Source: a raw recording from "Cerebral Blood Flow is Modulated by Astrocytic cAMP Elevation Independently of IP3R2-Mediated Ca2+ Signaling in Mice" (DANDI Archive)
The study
Astrocytes wrap the brain's blood vessels. The authors ask whether a rise in astrocyte cAMP changes vessel diameter, and whether that needs calcium release through the IP3 receptor type 2 (IP3R2). bPAC, a bacterial enzyme that makes cAMP under blue light, was expressed in mouse cortical astrocytes by AAV; other mice serve as comparisons.

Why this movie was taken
It is one of many recordings, from the comparison group for the bPAC mice. Awake male, 12 weeks; somatosensory cortex from above, one-photon macroscope. The metadata list an Itpr2 (IP3R2) strain, but the caption says only control, so the exact genotype is unsure. Albumin-mScarlet labels plasma, so surface vessels are bright. Left: fluorescence. Right: smoothed change from the first 14 s (grey none, white brighter, black dimmer, ±5%). Bright lines along both walls mean widening, dark lines narrowing; one of each means movement. Blue light: 14.2 to 15.2 s; its leak can dim all vessels. Clip 0 to 89.4 s, 150 frames, three raw frames averaged in each (about 0.6 s); excerpt of a longer recording. Small sideways shifts corrected, broad brightness changes divided out; slow even brightening may be background bleaching. Scale not recorded.

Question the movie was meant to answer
Does the blue-light pulse alone change surface vessel diameter in a control mouse, and if so, where and when?

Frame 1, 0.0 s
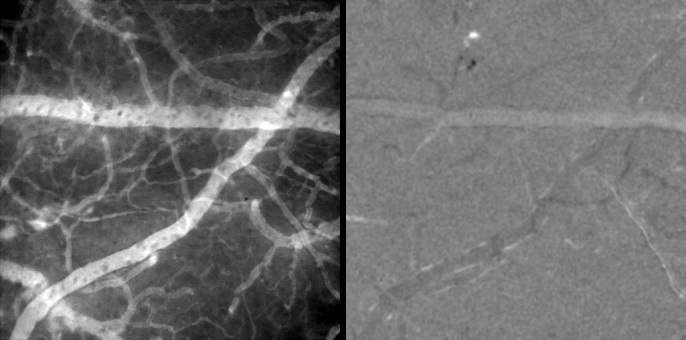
Surface (pial) vessels of an awake mouse's somatosensory cortex carry plasma labelled with albumin-mScarlet, so each bright outline marks a lumen. Arteriolar smooth muscle sets vessel diameter through its calcium and tone. Astrocytes, unlabelled here, wrap vessels within the cortex and may influence that tone. In bPAC mice, blue light would raise astrocyte cAMP; this control asks whether the pulse at 14.2 s changes diameter without that drive. Its exact IP3R2 genotype is uncertain.

The smooth, sparsely branched diagonal trunk is probably an artery and the broad trunk it crosses probably a vein, judging by form and behaviour alone.

No blue light has yet been given, but the network is not still. Bright lines flank stretches of the diagonal trunk, most clearly in its lower part, so it is slightly wider than its own 14 s average, as expected from spontaneous vasomotion or arousal-related changes in tone. A thin side vessel also has a bright line along its course, which could be slight widening or movement. The probable vein is faintly brighter inside with partly darkened margins, perhaps slightly narrower, though plasma signal or focus could contribute. Any light response must therefore stand out from this resting fluctuation.

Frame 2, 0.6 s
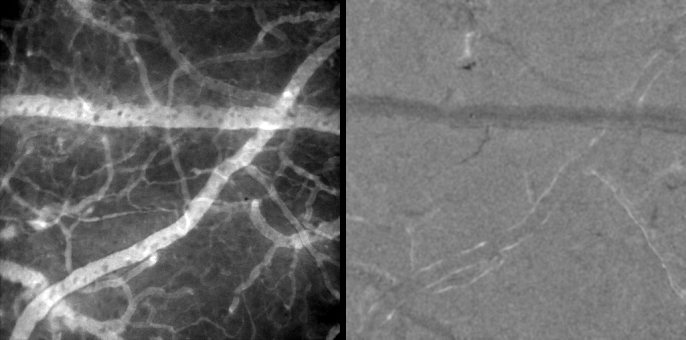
The probable artery stays slightly wider than its own baseline average, and the widening now shows along more of its length. Bright lines flank both walls above the crossing and in the lower trunk. Between these stretches only one wall is clearly bright, so a small sideways shift could contribute there. Its smooth muscle is probably somewhat relaxed in this awake animal, although 0.6 s is short for a change in tone, and pulsation or slight brain motion may explain part of the difference. The thin side vessel keeps its bright line, so that change is not single-frame flicker.

The probable vein's lumen has gone from faintly brighter to dimmer along its whole length. A change this fast and uniform more likely reflects shifting red-cell and plasma content, or focus, than wall movement. That weakens the earlier suggestion of narrowing, though its lower margin remains faintly dark in places. All this precedes the light pulse.

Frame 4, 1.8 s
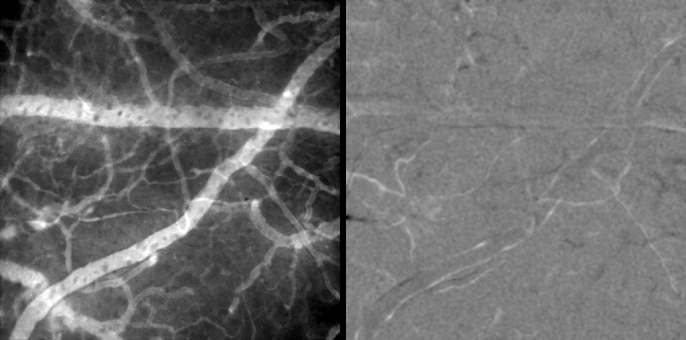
The probable artery keeps its slight widening before any light. Bright lines strengthened along both walls at 1.2 s, in the lower trunk and above the crossing, then weakened by 1.8 s without disappearing. Paired lines support real dilation over a sideways shift in these stretches, most simply a small spontaneous relaxation of smooth muscle, although pulsation averaged into each frame could explain the waxing and waning.

Several thin vessels beside the trunk and below the vein now brighten along their courses, many of them different from those that were bright at 0.6 s. Such abrupt, vessel-by-vessel switching probably reflects changing red-cell and plasma content: fewer red cells leave more labelled plasma and less absorption. Coordinated diameter change is less likely.

The probable vein's dimming has faded to near baseline within about 1.2 s, supporting passing blood content or focus as its cause. A thin dark line remains on its lower wall only, so movement is more likely than narrowing.

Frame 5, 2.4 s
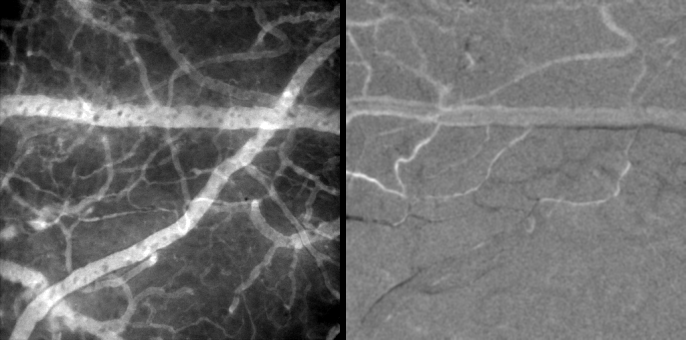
The venous side now changes together. Tributaries below the probable vein, already faintly bright at 1.8 s, brighten further, and by 2.4 s the vein's lumen and several branches joining it from above are bright too. Tributaries leading and trunk following fits plasma-richer blood draining downstream, and the shared behaviour strengthens the trunk's identity as a vein. Near the junctions, the vein carries separate bright bands with a greyer centre, probably because joining streams flow side by side before mixing. Those bands could mimic widening, but the brightness extends into the lumen, and farther along the lower wall is dark, so dilation is not established.

The probable artery has lost most of its paired bright lines; one wall of its lower stretch is dark. Its small widening has therefore largely ended, with slight movement probably contributing. Some thin vessels near it dim, perhaps arterioles narrowing or changing content. These fluctuations arise without blue light.

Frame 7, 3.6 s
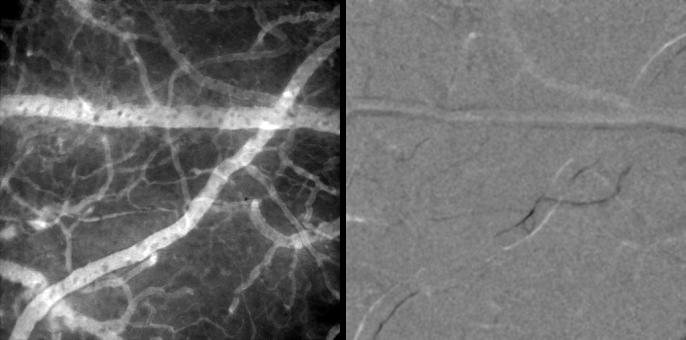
The tributaries have passed their plasma-richer blood downstream, which supports the drainage reading. At 3.0 s the lower tributaries stay bright only near the probable vein, most clearly in the winding one, while the vein brightens across its lumen. A broader branch joining near the crossing brightens then too. By 3.6 s most tributaries are near baseline and that branch is fading. The vein now has slightly dark margins around a faintly bright centre. Tributary blood probably flows along its edges and changes first, although slight narrowing would look similar.

The probable artery shows short, incomplete dark lines on both lower walls at 3.0 s, a hint of brief narrowing. At 3.6 s one wall is bright and the opposite one dark, with the sides swapping along its length, so it is mainly flexing, perhaps with pulsation or brain movement. A thin vessel beside it flips from bright to dark, probably from changing blood content. Blue light is still off.

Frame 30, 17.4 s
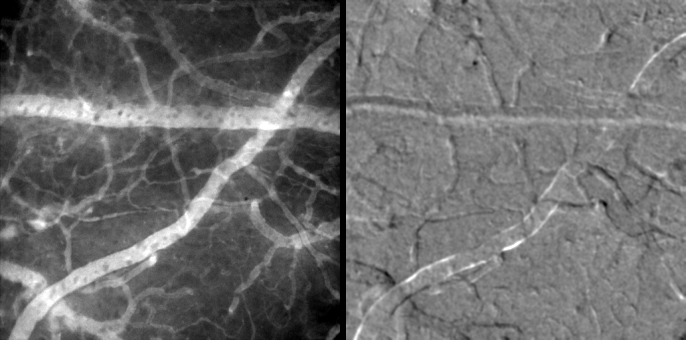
The arterial tree has just dilated sharply and largely recovered, although no bPAC should be present. Until the pulse its width only wandered by 2 to 3%, with slight narrowing near 5.4 s and again at 12.0 to 12.6 s; the small rise at 13.8 s is about 1%, within that resting range. From 14.4 s both walls moved outward along the trunk, above the crossing and in side branches, reaching 11 to 22% at 15.6 s. By 17.4 s about 4% remains.

Smooth muscle probably relaxed within a second of the light and regained tone within two to three more. A response to the pulse is likely, because a second recording of this mouse shows a flat artery beforehand and a similar dilation peaking at 15.6 to 16.2 s. Blue light can relax arteriolar smooth muscle directly in naive mice (PMC5290324), but a startle or arousal could do the same; brief body movements also change cortical blood volume (PMC8802326). Relief-like shading from 15.0 s suggests the tissue moved slightly, though too little to explain two walls moving apart.

The probable vein did not clearly widen. Its lumen dimmed at 14.4 s, brightened by 15.6 s and faded; leak may add a little to the dimming, but changing blood content explains most of it. One vessel crossing it brightened with the trunk and may be an arteriole.

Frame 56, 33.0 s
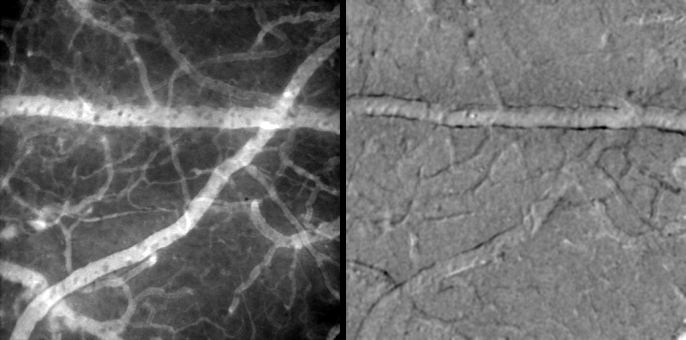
The brief arterial dilation has ended, and the probable vein is now narrower than before the pulse. The artery first widened once more, by about 5% at 22.2 s, with bright walls in the trunk, above the crossing and in side branches, and was back at resting width by 23.4 s. That smaller wave needs no second flash, so spontaneous or movement-linked relaxation of smooth muscle is its simplest cause. The one dark wall along the lower trunk afterwards marks a small shift, since both walls moved the same way.

The vein begins to narrow from about 22 s and is about 5% narrower by 30 to 33 s. Dark lines hold along both walls, and the two walls have moved inward about equally while the lumen dims and brightens, which favours real narrowing over blood content or displacement. Veins have little contractile muscle, so this one is probably emptying passively or being squeezed as pressure changes around it. Red-cell-rich streams along its edges may exaggerate it, since several tributaries below it are dark.

The narrowing starts several seconds after the arterial dilation, so a link to the light is possible but unproven. A thin vessel near the crossing turns from bright to dark within seconds, so resting fluctuation continues.

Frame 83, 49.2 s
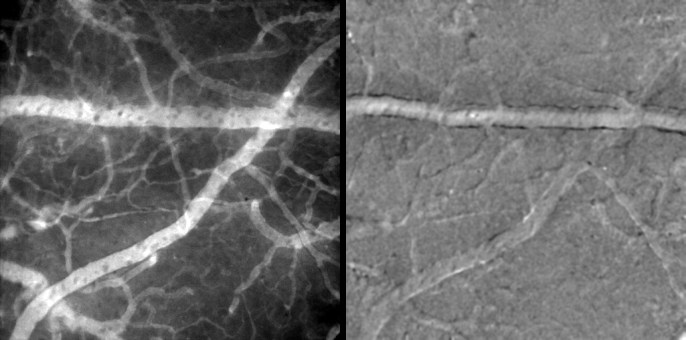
The probable vein has stayed narrower than before the pulse, some 35 s after it, while the arterial tree has widened and relaxed back once more. From about 38 to 43 s the trunk was 3 to 4% wider, most at 41.4 s, when its walls, the stretch above the crossing and several side branches were bright together; by 43.2 s it was back at resting width. This third, slower wave is far smaller than the one at the pulse and needs no light, so spontaneous or arousal-linked vasomotion fits best.

Dark lines edge both venous walls from 45.6 to 49.2 s, as at 33.0 s, even as the lumen swings between bright and dim within a second. The lower line breaks where a tributary enters, as expected if it marks the free wall. The vein is still about 4% narrow, slightly less than at 33.0 s. Its narrowing outlasts each arterial wave and so does not simply mirror arterial width. It probably reflects lower venous filling or pressure from outside, though slow focus drift could contribute.

A straight side branch below the crossing stays bright from 45.6 s, perhaps from slight dilation or plasma-richer blood. Several venules beside the trunk have lost their darkness. No lasting arterial response to blue light is apparent.

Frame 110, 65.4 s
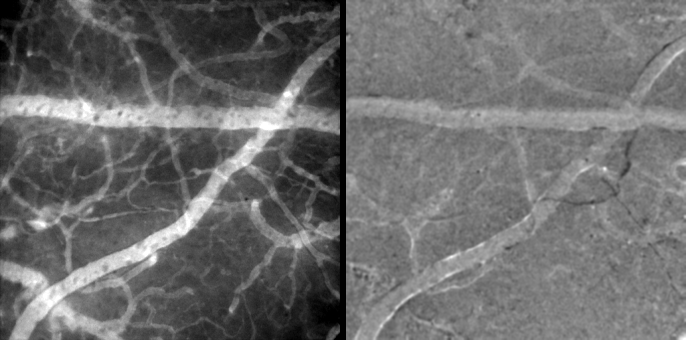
The probable vein has regained nearly its pre-pulse width, so its narrowing was temporary. The paired dark wall lines are gone at 61.8 s, leaving only short dark and bright stretches along the lower wall. They stay largely absent as the lumen brightens from 63.0 s, so lumen content alone does not produce them. Passive refilling is the simplest explanation, and this recovery argues against steady focus drift as the cause.

The arterial trunk still fluctuates without settling into a lasting change. Its lower walls are partly bright at 61.8 s, darker on one side at 63.6 s and brighter again by 64.8 s, while above the crossing one wall is bright and the other dark. That fits movement, perhaps with small vasomotion. A thin vessel arching beside the trunk darkens, fades and darkens again within about 3 s, probably from red-cell-rich blood or brief narrowing. About 50 s after the light, no sustained arterial response is evident.

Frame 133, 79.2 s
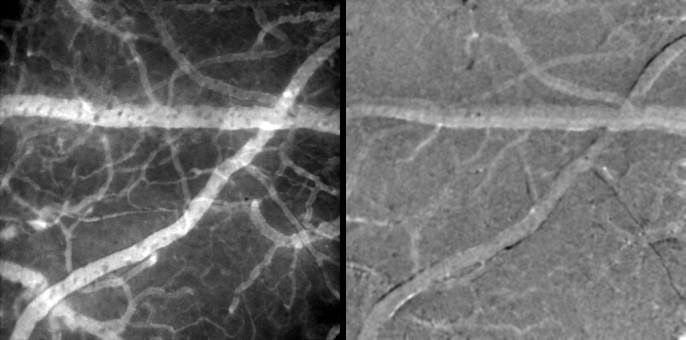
The arterial tree keeps making small waves about a minute after the light, while plasma-richer blood passes through the venous side. The trunk narrowed by about 2% from 66.6 to 70.2 s, with dark walls and a dark side vessel, then widened slightly at 70.8 to 71.4 s. Its lower stretch had mostly bright walls at 75.6 s. Dark lines appear by 77.4 s, flank much of the trunk by 78.0 to 78.6 s, when it is again 2 to 3% narrow, and partly fade by 79.2 s. A side branch below the crossing and the suspected arteriole crossing the vein turn from bright to dark with it, which supports their arterial identity. Smooth muscle probably regained tone, although the mainly one-sided line above the crossing suggests movement too.

Venous tributaries brighten before the vein peaks at about 78.6 s, repeating the drainage pattern of 2.4 s; a similar wave passed at 72.6 to 73.2 s. The arching vessel turns from dark to bright with them, favouring blood content over narrowing there. The vein's lower wall was bright at 75.6 to 76.2 s without a matching upper line. Its width is now at or just above its pre-pulse value, so slight overfilling and a small shift are both possible. Repeated arterial waves of this size favour spontaneous fluctuation over a light response.

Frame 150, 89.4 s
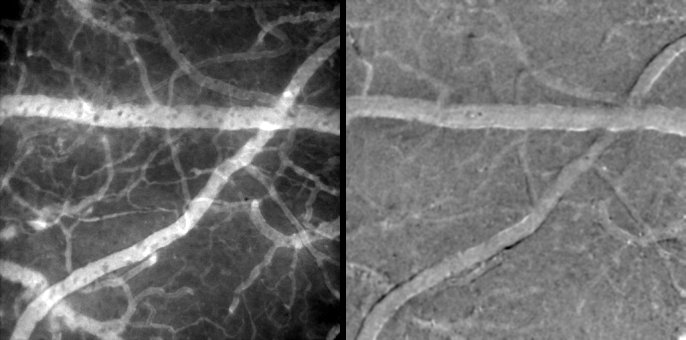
The probable vein, once narrowed, is now slightly wider than before the pulse, by about 2 to 3%, and it carries streams of different composition side by side. At 86.4 to 87.0 s plasma-richer blood brightens both margins around a darker, probably red-cell-richer core, while the upper tributaries are bright. By 87.6 s the contrast across the lumen has evened out; the vein dims at 88.2 s and brightens throughout by 89.4 s. The wide bands reaching into the lumen reflect content, but the thin bright lower wall persists as content changes and the upper wall has not moved inward with it. Slight passive overfilling therefore fits better than displacement alone, though slow focus drift could contribute.

The arterial trunk, its side branch and the suspected arteriole lose much of their darkness and partly brighten at 87.0 to 87.6 s, then darken again by 88.8 s. Smooth muscle probably relaxed briefly, by about 2% of trunk width, though largely one-sided lines also suggest movement.

No sustained arterial change follows the light. The dilation at the pulse was several times larger than any other wave in the clip, so a brief response to the light, or to the animal noticing it, is more likely than coincidence.

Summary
Arteriolar smooth muscle sets inflow to this awake cortex, while thin-walled venules and veins drain it and probably follow pressure and filling. Labels are by form and behaviour. Before the light the probable artery wandered by 2 to 3% in width, slightly wide at 0 to 1.8 s and slightly narrow near 5.4 s and 12.0 to 12.6 s. Plasma-richer blood brightened tributaries, then the probable vein.

From 14.4 s the artery and its branches dilated, peaking 11 to 22% wide at 15.6 s, with about 4% left at 17.4 s and resting width from about 18 s. Smaller waves followed, about 5% at 22.2 s and 3 to 4% at 39 to 42 s, then fluctuations of 2 to 3%, including slight narrowing at 66.6 to 70.2 s and 78.6 s. The vein narrowed from about 22 s, was about 5% narrow at 30 to 36 s with both walls drawn in, recovered by about 62 s, and ended 2 to 3% wider than before the pulse. Its plasma content pulsed throughout.

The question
Yes, probably, but only briefly. In this control, the artery dilated along the trunk, above the crossing and in side branches from 14.4 s, within a second of the light. The slight rise at 13.8 s lies within resting fluctuation, whereas the peak is several times larger than any other wave in the clip. A second recording of this mouse shows a flat artery before the pulse and a 15 to 20% dilation peaking at 15.6 to 16.2 s, which argues against coincidence. Two other control mice differ: one shows at most about 2.5%, the other a weaker, noisier widening in part of one vessel, so the response is not uniform.

The movie cannot separate direct relaxation of smooth muscle by light, known in naive mice (PMC5290324), from startle or arousal. Tissue shading at the pulse, in both recordings of this mouse, suggests movement, so arousal is plausible. The vein did not clearly widen at the pulse; its later narrowing has no proven link to the light, and slow focus change could contribute. No lasting arterial change followed. The uncertain genotype means this cannot test IP3R2.

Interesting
1. An artery without bPAC dilates at the pulse in two recordings of one mouse, but hardly in another control. Direct photorelaxation should grow with light dose, whereas arousal should fade with habituation or masking. Confidence is high for the dilation, moderate for a link to the pulse and low for the cause. Varying dose, giving masked or off-target flashes, and filming the face and body would separate them.

2. Venous narrowing starts several seconds after the main arterial dilation, outlasts it by tens of seconds, then reverses into slight widening while the lumen keeps pulsing. Changing pressure in the closed skull could compress the vein; in other awake mice, large draining veins lose blood at locomotion onset, perhaps making space (PMC11931294), though that loss is much faster. Confidence is moderate for narrowing and low for cause. Depth-resolved two-photon diameters with intracranial pressure, in light and no-light trials, would help.

3. The vein's lumen brightens roughly every 3 to 5 s, before and after the light. Varying red-cell fraction is likely. Arteriolar vasomotion is a possible driver, but venous brightening follows arterial widening by about 2 s only weakly and not throughout, and aliased breathing or heartbeat is possible. Faster imaging with labelled red cells and breathing and pulse recordings would test this.

4. Plasma-richer streams brighten the vein's margins around a darker core, at 2.4 s and again at 86.4 to 87.0 s. Tributary blood may remain layered before mixing, so single-line brightness could misreport width or mean haematocrit. Confidence is moderate; tracking labelled red cells across the lumen below each junction would test it.

